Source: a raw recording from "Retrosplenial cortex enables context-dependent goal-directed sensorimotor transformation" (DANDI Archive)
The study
Thirsty head-fixed mice lick for water after a brief whisker deflection, rewarded only under one of two background noises, or after a tone, always rewarded. The authors image left dorsal cortex to ask how context changes activity flow from sensation to movement.

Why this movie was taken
It is one of many sessions, a calcium-insensitive control with a local blue laser. Mouse PB195 is awake; the marker is tdTomato and ChR2 is probably absent (line inferred, no usable genotype). Brightness changes reflect blood, movement or stray light, not calcium. One dF/F panel, black -2.9% to white +6.7%, relative to each pixel's 25th percentile; no haemodynamic, motion or bleaching correction. Anterior is right, lateral up, midline along the bottom; the top right corner is outside the brain. Pixels 27.8 µm, enlarged 2x; single cells unresolved. Each frame averages 5 raw frames (0.1 s). Four 5 s trials are joined without the pauses, under brown noise (whisker unrewarded): 0 s tone (first lick ~0.6 s, water); 5 s whisker deflection; 10 s tone; 15 s no stimulus; no lick response in the last three. Laser timing is uncertain; it is aimed just off the left edge, except in the third trial (x 83%, y 31%).

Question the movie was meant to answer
Without a calcium signal, does brightness change around stimuli, licking or laser light, and if so where and when?

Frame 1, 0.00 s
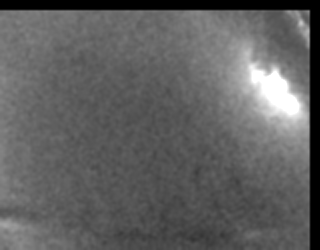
The left dorsal cortex of a thirsty, awake mouse is at rest as a rewarded tone begins. In this circuit, sound or a whisker deflection normally excites sensory areas, and activity reaches frontal and motor cortex that drive the tongue; in related work the background noise decides whether a whisker touch is worth licking for. Here the cells carry tdTomato, whose fluorescence does not follow calcium, so spiking is invisible. What can still change the signal is the tissue around the marker: arterioles dilate and haemoglobin absorbs more light, veins and the sagittal sinus shift in volume, and the brain moves with licking. The session tests how large those changes are, and whether the laser adds its own.

Most of the cortex sits within about 1% of its own baseline, with no patch matching a sensory or motor area. Near the midline at the posterior end, a thin dark line beside a pale streak probably marks a vessel or slight displacement. The exception is a ragged patch beyond the display limit along the anterolateral brain margin, fading into neighbouring cortex. It is present before any lick and cannot be calcium. Because each pixel's zero is its 25th percentile, the patch need not be extra light: it says only that this margin is now well above its dimmest quarter of the clip, which could be its ordinary resting state.

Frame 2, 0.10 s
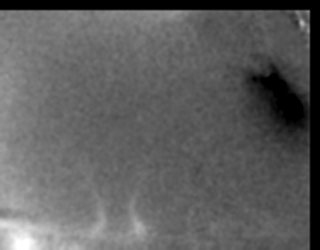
The cortex still shows no patch in auditory or motor areas a tenth of a second into the tone, as expected of a marker blind to calcium, but the veins and the tissue edge change. Two thin branches running into the midline brighten, and so does a patch at its posterior end; the branches are probably veins draining into the sagittal sinus. Less blood over the tdTomato would unmask its light, as would a slight shift of the brain. The branches lack clear dark partners, so a sideways shift alone does not explain them. Tone-driven arteriole dilation typically takes about half a second or more, so a heartbeat, breath or small body movement is likelier; laser scatter could add to the posterior patch.

The anterolateral patch flips from saturated bright to well below its baseline within nearly the same outline. Neither a calcium response nor slow blood-volume change does that, which strengthens the case for changing stray light or movement at the brain margin.

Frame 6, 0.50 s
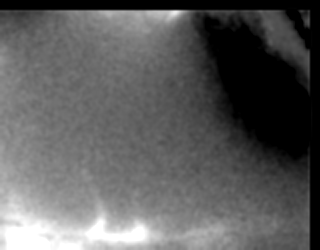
The mouse is probably tensing or moving its face and body toward the spout, since the tissue margins change well before the first lick at about 0.6 s. Over 0.4 s the midline brightens progressively, from about 4 to 6%: the bases of the two presumed veins strengthen and join along what is probably the sagittal sinus, while the thin outer part of the more anterior branch fades. Less blood or a displaced brain could both do this. A heartbeat, suggested earlier, now fits poorly: a mouse heart beats roughly ten times a second, so beats largely average out within one frame and would not build for 0.4 s.

The anterolateral cortex darkens over a widening area, in steps: the dark zone grows nearly sixfold by 0.3 s, pauses, then jumps again by 0.5 s. It has a sharp limit toward the brain margin and a graded one inward. It began too early for tone-driven arteriole dilation, so movement or fading stray light is likelier, though blood may add to it late. The lateral margin brightens, while central cortex hardly changes. Such edge signals could be mistaken for frontal or midline activity preceding a lick.

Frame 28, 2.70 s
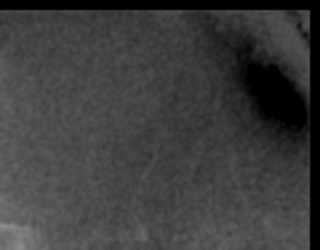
The mouse has probably gone from licking and drinking back towards rest, and the cortex shows at least two processes with different timing. The posterior midline and the presumed veins peak at the first lick (0.6 s), lose about 2% at 0.7-0.8 s, and return to full brightness at 0.9-1.2 s and again at 1.5 s. They then fade, collapse between 2.1 and 2.3 s, and rebound once at 2.6 s. In other mice, licking and chewing are among the strongest causes of brain movement (PMC12119086), which suits these reversals. Central cortex dims broadly by roughly 1.4%, from about 1.5 s to slightly below its baseline at 2.3 s. Arteriole dilation after movement commonly develops over one to a few seconds, so added haemoglobin could cause this dimming, as could a simple return of brain position or stray light.

The anterolateral dark zone narrows by about half at 0.9 s, widens again, and is widest at 2.3 s, after the midline has faded; it then shrinks to a quarter by 2.7 s. The lateral margin follows it only loosely, falling by about 3% from 0.6 to 1.0 s and staying near baseline while the zone re-widens. Such reversals do not fit slow blood volume; tongue, jaw or head movement altering light at the brain edge is likelier. My earlier picture of steady darkening there held only before the lick.

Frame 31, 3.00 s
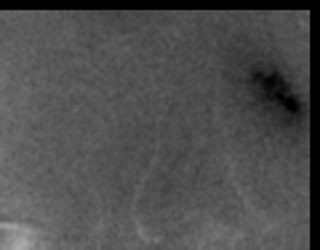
The mouse probably shifts its face, jaw or head again, because the anterolateral brain margin recovers most of its light within 0.1 s, far faster than blood can clear from tissue. What was left of the saturated dark zone collapses to a faint remnant by 2.8 s, completing the shrinkage that began after 2.3 s. It then re-darkens along nearly the same narrow strip, most strongly at its anterior end. Such a reversal again points to movement or changing stray light.

Two presumed veins follow another course: they re-emerge as thin bright lines along much of their length over 0.2-0.3 s. They are not the same pair as at the tone. One is the more anterior of the early branches; the other is a third vessel still farther forward, clearest at 2.9 s; the most posterior branch stays faint. Central cortex lightens gradually by a few tenths of a percent, back to about its baseline. Less blood over the tdTomato could explain both, but so could the brain settling. Because this lightening is diffuse and starts so soon after the dimming, it weakens, without excluding, slow arteriole dilation as the main cause of that dimming.

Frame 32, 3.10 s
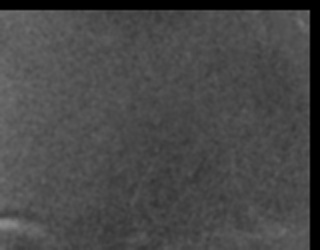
The brain most likely settles back towards its resting position as the mouse's face, jaw or head movement ends, because three separate structures change together within 0.1 s. The anterolateral margin, which had re-darkened by 3.0 s, regains at least about 3% and becomes nearly indistinguishable from the cortex beside it. Both presumed veins fade almost to background. At the posterior midline, the broad pale patch narrows to a bright streak with a thin dark line on its lateral side.

That paired edge is what a vessel or sinus border gives when it is slightly displaced, and it resembles the first frame. Blood could not clear from so much tissue this fast. Stray light going off could restore the margin but would not readily explain the paired edge, although it may contribute.

I treated the veins as following a separate course at 3.0 s; their joint fading now makes a shared movement more likely, with venous volume still possible. Central cortex dims only slightly, close to flicker.

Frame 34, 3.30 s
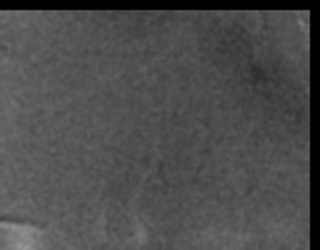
The brain probably shifts again with another face, jaw or tongue movement, so the settling I described at 3.1 s was only a brief pause. By 3.2 s the posterior midline streak has swelled into a broad patch, roughly 2% above baseline, which persists at 3.3 s with a sharp lateral border and a thin dark rim. That rim again suggests a displaced vessel or sinus edge.

At 3.2 s the more posterior of the two presumed veins brightens along its length while a vessel-like line between them turns dark. A shared loss of venous blood would not easily give opposite signs, so this favours displacement; by 3.3 s mainly the brightened vein's base remains.

The anterolateral margin briefly gains two bright spots, then darkens by about 1% in a wider zone reaching farther inward. This bright-to-dark change comes without a new tone, but it is only about a tenth the size of the opening flip, so it says little against a tone-locked cause for that one. In other mice, licking and chewing are among the strongest causes of brain movement (PMC12119086). Licking typically runs at 6-8 Hz, so 0.1 s frames could blur such cycles, though no tongue is visible here.

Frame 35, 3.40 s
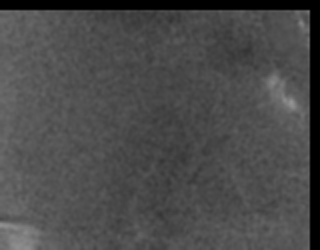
The anterolateral brain margin flips again, most likely because the mouse's jaw, face or head is still moving and changing the light there. Two bright spots joined by a pale strip, roughly 2% above baseline, replace much of the dark zone within 0.1 s. They recall the pair at 3.2 s, so this edge has gone bright, dark and bright again in about 0.2 s. Blood volume cannot swing that fast. Licking could, but with one frame per 0.1 s the true rhythm cannot be read. A dark remnant persists just posterolateral to the bright strip, as a moving shadow or displaced edge might leave.

The posterior midline patch stays bright behind its thin dark rim while the vein base nearly fades. The shared movement I favoured at 3.1 s therefore cannot be the whole story: the margin probably has an additional light source or shadow. Central cortex barely changes.

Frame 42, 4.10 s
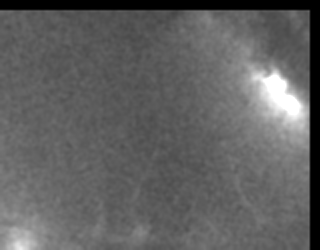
The brain margin is probably returning to the optical state it had before licking, as the mouse's jaw and face settle. The anterolateral edge brightens from about 2% above baseline to beyond the display limit (at least 6.7%) over 0.7 s, with a small dip at 3.6 s and the steepest gain by 3.9 s. Its two spots hold their places while they grow and merge, and a glow extends into neighbouring cortex and posterolaterally along the margin. Fixed spots of changing strength suggest light entering or scattering at a fixed tissue edge, probably shaded by movement earlier. The pair at 3.4 s was therefore the start of a sustained rise, not merely another rapid flip.

The posterior midline instead brightens, weakens at 3.8 s and recovers, so one shared cause still fails. From 3.9 s, presumed veins reappear, several by 4.1 s, while central cortex lightens by roughly 0.5%. Falling blood volume could add to this slow, diffuse change, but spreading stray light could also explain it.

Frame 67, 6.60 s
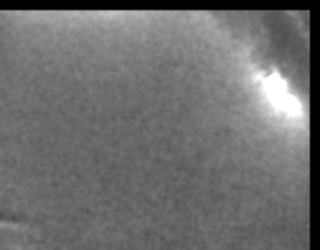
The brain probably jolts briefly when the whisker is deflected, although no lick response follows. Before the join at 5 s the mouse is settling: the anterolateral margin stays saturated, one presumed vein, clearest at 4.5 s, weakens, and the posterior midline fades a little. At 5.1 s, one frame into the new trial, the margin drops out of saturation to at most about 5%, while the posterior midline and vein bases brighten by roughly 1%. By 5.2-5.3 s everything reverses: the margin is saturated again, the midline swings about 4% to well below baseline, and central cortex loses about 1%. A cut pause cannot explain it, since the first frame after the join looks much like the last before it. A startle or face movement to the touch is likely, but chance movement is possible, and blood cannot reverse this fast.

No focal patch appears where whisker cortex would be expected; the loss is graded toward the midline. From 5.4 s the posterior midline shows the paired dark and bright edge of the first frame, suggesting a similar resting brain position. The margin then stays saturated, apart from a slight dip at 5.5 s, supporting a bright resting state that licking had darkened. The lateral margin brightens progressively to 6.6 s, and central and midline cortex lighten by roughly 0.5-1% after 5.8 s. Sensory-driven arteriole dilation would normally dim tdTomato, so falling blood volume, brain position or stray light fits better.

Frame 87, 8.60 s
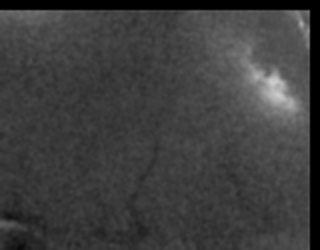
The cortex is probably filling with blood: more haemoglobin absorbs tdTomato's light, and this is the clearest blood-like change so far. Central cortex dims by about 0.6% from 6.6 to 6.9 s, holds until 7.9 s, then loses another 1% to slightly below baseline; the lateral margin loses nearly 4% in all. By 8.3 s two thin vessels running toward the midline emerge dark, sharper at 8.6 s, and tissue on both sides of the posterior midline streak darkens. The vessels lack clear bright partners, so displacement alone fits poorly, though it may contribute at the midline.

Whisker-evoked dilation should be focal over whisker cortex and usually starts within a second, whereas this is diffuse and late. Arousal or body movement is likelier. A faster pulse rides on top: the posterior midline dips at 7.0, 7.7 and 8.2 s, roughly every 0.6 s. Slow breathing could pulse the sinus, although rodents usually breathe at 2-12 Hz (PMC5920025); a heartbeat folded down by ten frames a second is possible too.

The anterolateral margin behaves separately: its saturated patch more than doubles at 7.9 s while central cortex does not brighten, then falls to below 5% within 0.1 s at 8.6 s, too fast for blood. The mouse may be moving its face or head despite no lick response, so darkening of this margin is not specific to rewarded licking.

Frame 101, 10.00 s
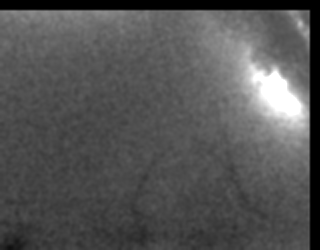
The mouse is probably moving again late in the unrewarded whisker trial, and the blood-filling I favoured at 8.6 s now looks weaker. The dark vessels are strongest at 8.9 s but nearly gone by 9.1 s, while central cortex lightens by roughly 1% to 9.5 s. Venous volume may contribute, but a reversal this quick suits brain displacement better. The anterolateral margin had already refilled by 8.7 s and wavers near the display limit.

At 9.6 s the anterolateral margin drops out of saturation again, to about 5%, as the posterior midline darkens. By 9.7-9.8 s it is saturated once more, while the midline reaches the display's lower limit, the vessels darken again and the lateral margin keeps brightening. Opposite changes at the medial and lateral edges suggest a tilt or shift of the brain, but the joint dimming at 9.6 s shows that they can also move together; stray light possibly adds laterally.

At 10 s a new tone trial begins after a cut pause, so the clearer anterior vessel cannot be credited to sound, and the midline was already recovering at 9.9 s. This trial's laser is aimed close to the anterolateral patch, yet the patch is no larger than just before the join, so nothing here shows the laser adding to it.

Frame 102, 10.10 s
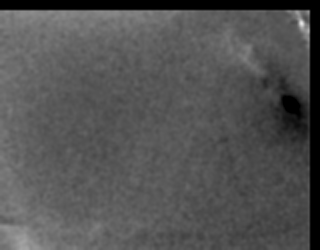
The mouse probably makes a fast face or body movement to the tone, though no lick response follows: at its core, the anterolateral brain margin falls from beyond the display's upper limit to below its lower one, roughly a 10% loss in 0.1 s. The first tone gave the same flip, and the whisker deflection gave a smaller, one-frame drop at the same delay, without falling below baseline. I earlier called a stimulus-locked cause weak; three stimuli out of three now make it more plausible, although similar fast drops also occurred at 8.6 and 9.6 s without one. In other mice, sounds evoke small stereotyped movements, including startle-like responses within 50 ms (PMC9905016).

The posterior midline does the opposite, rising from dark to bright beside a thin dark line, and both dark vessels almost vanish. Blood cannot refill or clear this quickly, so a brain tilt or shift fits. Laser light switching off could contribute at the anterolateral margin, where it is aimed in this trial, but the first tone gave a similar flip with the laser aimed elsewhere. Central cortex lightens slightly, with no auditory or motor patch.

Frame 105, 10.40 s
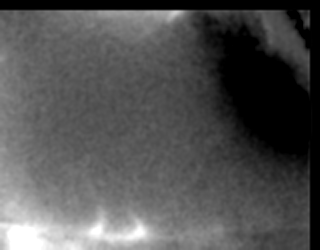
The mouse probably keeps moving its face or body after the tone, displacing or tilting the brain, with no lick response in this trial. The anterolateral margin darkens little at first, then spreads rapidly inward from 10.2 to 10.4 s, falling below -2.9% over a wide zone with a sharp outer edge. Meanwhile the bases of both presumed veins brighten and join at the midline, and its posterior end saturates, while central cortex barely changes.

The first tone produced much the same sequence, so I should not have tied it so closely to an approaching lick: a tone-evoked movement could suffice. Tone-driven arteriole dilation would normally be slower, and the bloodless corner outside the brain also flips from bright to dark, which favours movement or stray light. The laser is aimed near this margin, but switching it off would not readily explain progressive spreading or the midline brightening. In a calcium recording, this could pass for frontal suppression with midline activation.

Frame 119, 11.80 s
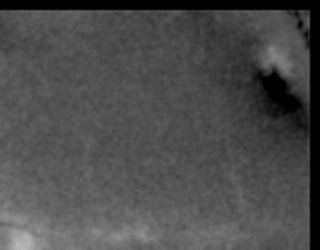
The mouse probably holds a shifted face, jaw or body posture for about 1.5 s after the tone, then relaxes quickly. The anterolateral margin darkens further inward by 10.6 s and stays below -2.9% over a wide zone until it begins to narrow at 11.6 s. The posterior midline and joined vein bases stay bright, with short dips at 10.7 and 11.2 s, and the thin vein branches come and go faintly. The lateral margin brightens to about 3.6% at 10.8 s but has lost most of that by 11.2 s, well before the rest, so it does not follow the same cause throughout.

The midline then falls from about 5.5 to 2% within 0.1 s, at 11.7 s, and by 11.8 s the dark zone has collapsed to a small remnant beside a new bright spot. Blood could not change so widely this fast, so the brain returning towards rest fits best. Laser light could contribute at the margin, but not readily at the distant midline.

Central cortex ends about where it began, without a focal auditory dimming. I tied the first trial's sustained midline signal to licking and drinking; here a similar one persists without a lick response, so drinking is not required.

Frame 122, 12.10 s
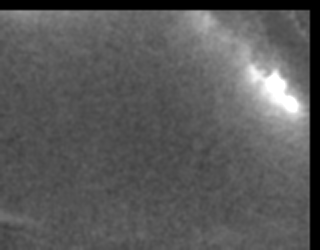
The brain most likely snaps back to its resting position as the mouse relaxes its face, jaw or head. The anterolateral margin rises from below -2.9% to above 6.7% in 0.3 s, at least 9.6%. The saturated patch lies almost wholly within the two-lobed outline of the dark remnant, so a fixed structure at the tissue edge is reversing its signal, and dim baseline fluorescence there would exaggerate any change. Just beyond the margin the signal barely changes, while the corner outside the brain brightens by about 1%, so part of the swing reaches places without brain tissue. Changing shade or stray light therefore shares the work with displacement; laser light, aimed here in this trial, could contribute.

The posterior midline stays bright through 11.9 s, slightly stronger than before, then collapses by 12.1 s to a faint streak, so I placed its return to rest too early at 11.8 s. Central cortex dims by only a few tenths of a percent. The margin went from a wide dark zone to saturation in about 0.4 s here, against about 1.1 s after licking, so drinking may prolong the disturbance without being needed to start it.

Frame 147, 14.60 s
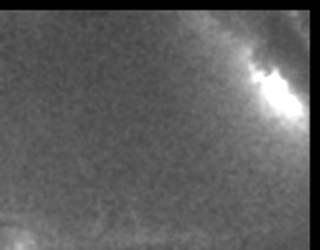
The brain probably keeps shifting in small steps after the tone response, so the resting position I inferred at 12.1 s was brief. By 12.4-12.5 s the saturated anterolateral patch enlarges more than fourfold and the posterior midline and lateral margin brighten together. The lateral margin then loses nearly 2% in one frame at 12.6 s and turns dark by 12.9 s, as the patch shrinks and thin presumed veins appear bright. A focal auditory dilation would be unlikely to arise this abruptly nearly 3 s after tone onset. Laser light could enlarge the patch, but not readily explain the distant midline.

Cortex dims unevenly to 13.1 s: by about 4% at the lateral margin and 2% posterolaterally, but only about 0.7% centrally. It partly recovers, dims again by 13.7 s, and the posterior midline falls below baseline by 13.8 s. Haemoglobin added by dilation after the movement could contribute, as after licking, but the abrupt start and the lateral gradient fit brain position or stray light better, and about half the posterolateral loss reverses by 14.2 s, when the midline is pale again. The patch is then smaller, not larger, so it varies partly independently. By 14.6 s it has grown again and faint vein bases return.

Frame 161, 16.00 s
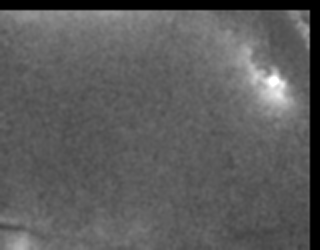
The mouse probably makes a spontaneous face or body movement, since brain position seems to shift about 0.8-1 s into a trial with no stimulus and no lick response. For the first half second after the join at 15 s, the cortex is nearly steady, apart from a short 1% dip at the posterior midline, and the anterolateral margin stays saturated. Both tones flipped that margin within 0.1 s and the whisker deflection briefly dimmed it, so its steadiness here supports stimulus-evoked movements, though this is only one trial without a stimulus.

By 15.8 s medial and posterior cortex dim by roughly 0.5-1% and the posterior midline darkens, while the anterolateral patch shrinks. Within another 0.2 s the cortex recovers and the midline turns bright behind a thin dark rim, too fast for blood to fill and clear. The lateral margin brightens as the patch collapses to one spot, without the tones' plunge below baseline. Laser scatter could add to the nearby posterior midline, but would not readily explain the dark rim or the distant loss. Such changes therefore need neither stimulus nor licking.

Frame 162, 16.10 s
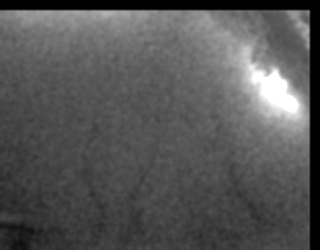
The brain most likely springs back as the brief spontaneous movement at 16.0 s ends, or swings past its resting position, with no stimulus or lick response in this trial. Within 0.1 s the anterolateral margin refills from one spot to its familiar saturated, ragged outline, the lateral margin brightens slightly, and the posterior midline falls from about 3% to near the display's lower limit. Medial cortex dims by roughly 0.7-1%. This medial loss with lateral gain repeats the late whisker trial, so a tilt fits both.

Three thin vessels, probably veins, emerge dark without clear bright partners, so a purely sideways shift is not enough; defocus or a quick rise in venous volume may add. In other mouse work, abdominal muscle contraction moves the brain rapidly, a possible cause here. Arteriole dilation is too slow. Laser light switching off could darken the nearby posterior midline, but would not readily explain the distant margin's gain.

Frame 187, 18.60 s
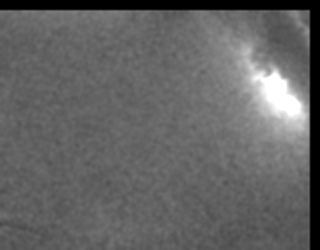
The mouse probably makes several brief, smaller shifts and then quietens, leaving the brain near rest. At 16.2 s the anterolateral patch collapses again to one spot and refills within 0.1 s. By 16.5 s the dark vessels have vanished and the posterior midline has turned from dark to pale, so 16.1 s was more likely a swing past rest than the return I offered first.

The patch then shrinks to 16.7 s, loses all its saturation for a single frame at 17.3 s, and is largest at 17.6 s. Such one-frame losses resemble the one after the whisker deflection, so that size of drop needs no stimulus. The posterior midline is brightest at 16.9-17.0 s, but it dims together with the patch at 17.1 s and hardly changes when the patch collapses at 17.3 s. The edges therefore no longer trade brightness consistently, which weakens a simple tilt; shade or stray light at the margin may act separately. The midline also dips about every 0.6 s (17.1, 17.7 and 18.4 s), as in the whisker trial, like a slow breathing or heart rhythm.

Central cortex lightens gradually by roughly 1% to 17.9 s, then dims by only a few tenths. Falling blood volume could contribute to the lightening, as could brain position. Arteriole dilation after the movement would instead dim the tdTomato, and no clear dimming appears within 2.5 s, unlike after licking.

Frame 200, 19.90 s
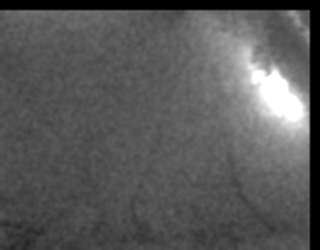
The cortex probably gains some blood while the brain also moves again, so the quiet state I described at 18.6 s did not last. Central cortex dims by roughly 0.7%, mostly by 19.0 s, and stays dim to 19.9 s. The most anterior presumed vein turns dark at 19.0 s and also stays dark to the end. More haemoglobin over the tdTomato could explain this persistence, as could a lasting change in brain position or illumination. If it is dilation following the movement at 16 s, it is late.

Faster changes ride on top. The posterior midline darkens at 19.0-19.1 s, partly recovers by 19.2 s, darkens again at 19.6-19.7 s and partly recovers. These dips continue the pulse of about 0.6 s seen earlier, so a breathing or heart rhythm fits them as well as a separate movement, and arteriole dilation does not. The anterolateral patch enlarges about fourfold between 19.0 and 19.2 s, starting while the midline is at its darkest, then halves gradually while the midline both recovers and dips. Medial and anterolateral edges are thus opposed at first but not afterwards; stray light may act separately there. With no stimulus or lick response, this control still produces changes that could pass for activity.

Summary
In this circuit, a tone or whisker touch normally excites sensory cortex, and activity reaches the frontal and motor areas that drive licking. tdTomato does not report that spiking. It shows haemoglobin absorption, brain movement and stray light.

The cortex rested at 0 s. Within 0.1 s of the tone the anterolateral margin flipped from beyond the upper display limit to below the lower one, then the midline and presumed veins brightened before the first lick (~0.6 s). While the mouse probably licked and drank, central cortex dimmed by roughly 1.4% (1.5-2.3 s), perhaps from added blood. The margin fluctuated until 3.4 s and resaturated by 4.1 s. Its bright state is probably the resting one, seen against a zero set by each pixel's dimmest quarter.

The whisker deflection (5 s) was followed at 5.1 s by a one-frame drop of the margin and a midline swing, but by no focal response over whisker cortex. Diffuse dimming and dark vessels came at 6.6-8.9 s and largely reversed by 9.1 s (vessels) and 9.5 s (cortex). The second tone (10 s) repeated the flip without a lick response, and the margin recovered by 12.1 s. Without a stimulus, the edges still shifted at 15.8-16.2 and 17.3 s, and cortex dimmed at 19.0-19.9 s. Brain movement probably dominates, with blood and stray light contributing.

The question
The movie answers partly. Brightness does change without a calcium signal, mostly at the anterolateral margin (at least 9.6%), the posterior midline and veins (up to about 6%). Both tones were followed by the flip within 0.1 s and by sustained midline brightening (to 2.2 s and 11.6 s), so a lick response is not required. The whisker deflection gave a smaller, brief change at the same delay. The no-stimulus trial stayed steady for 0.5 s, yet later showed similar brief changes, without the deep plunge. Central cortex changed by only about 1-1.5%.

Other control recordings temper this. In another session of this mouse a tone brought no plunge. In one without a laser, the same margin fell and the midline brightened about 3 s after the nearest whisker deflection, so neither laser nor stimulus is needed. In another control mouse, whisker and tone trials with licks gave this pattern within 0.5 s, and no-stimulus trials gave it later. A timed laser in another control trial left no spot like the roughly 9% ones it makes on jRGECO1a. Here the laser's timing is uncertain, and the patch did not grow when its aim moved close by, so no laser effect is visible, though a small one cannot be excluded. One or two trials per condition cannot establish reliability.

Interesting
1. Both tones, and more weakly the whisker deflection, darkened the anterolateral margin within 0.1 s, with or without a lick response. The mouse may make a reflexive facial or body movement; in other mice, sounds evoke startle-like movements within 50 ms (PMC9905016). Confidence is low to moderate for stimulus-locking, because similar brief drops came unprompted, and low for the cause. Face video and muscle recordings across many tones and sound levels, with the laser off, would test it.

2. The anterolateral margin and the posterior midline often changed oppositely (0.1, 5.1-5.3, 10.1, 16.0-16.1 s), but not at 9.6, 17.1 or 17.3 s. The brain may tilt as the jaw, face or body moves; licking and chewing are strong causes of brain movement (PMC12119086). Confidence is moderate for movement and low for tilt. Vessel tracking in depth with jaw and abdominal muscle recordings would test it.

3. The presumed veins appeared bright around 0.1-1.5, 2.9 and 4.5 s but dark at 8.3-8.9, 16.1 and 19.0-19.9 s, in the same places and without an opposite-signed partner, so a sideways shift alone fails. Venous volume may follow movement, or vessels may defocus. In other mice, haemoglobin in the large veins draining to the sagittal sinus falls early when running starts (PMC11931294), which would brighten tdTomato. Confidence is low. Reflectance imaging near 530 nm with vessel-diameter measurements would separate these.

4. The posterior midline dipped about every 0.6 s in quieter periods (such as 7.0-8.2 and 17.1-18.4 s), and also in another session of this mouse. Slow breathing or an aliased heartbeat could pulse the sinus. Confidence is moderate for the rhythm and low for its source. Faster frames with a breathing and heart monitor would decide.

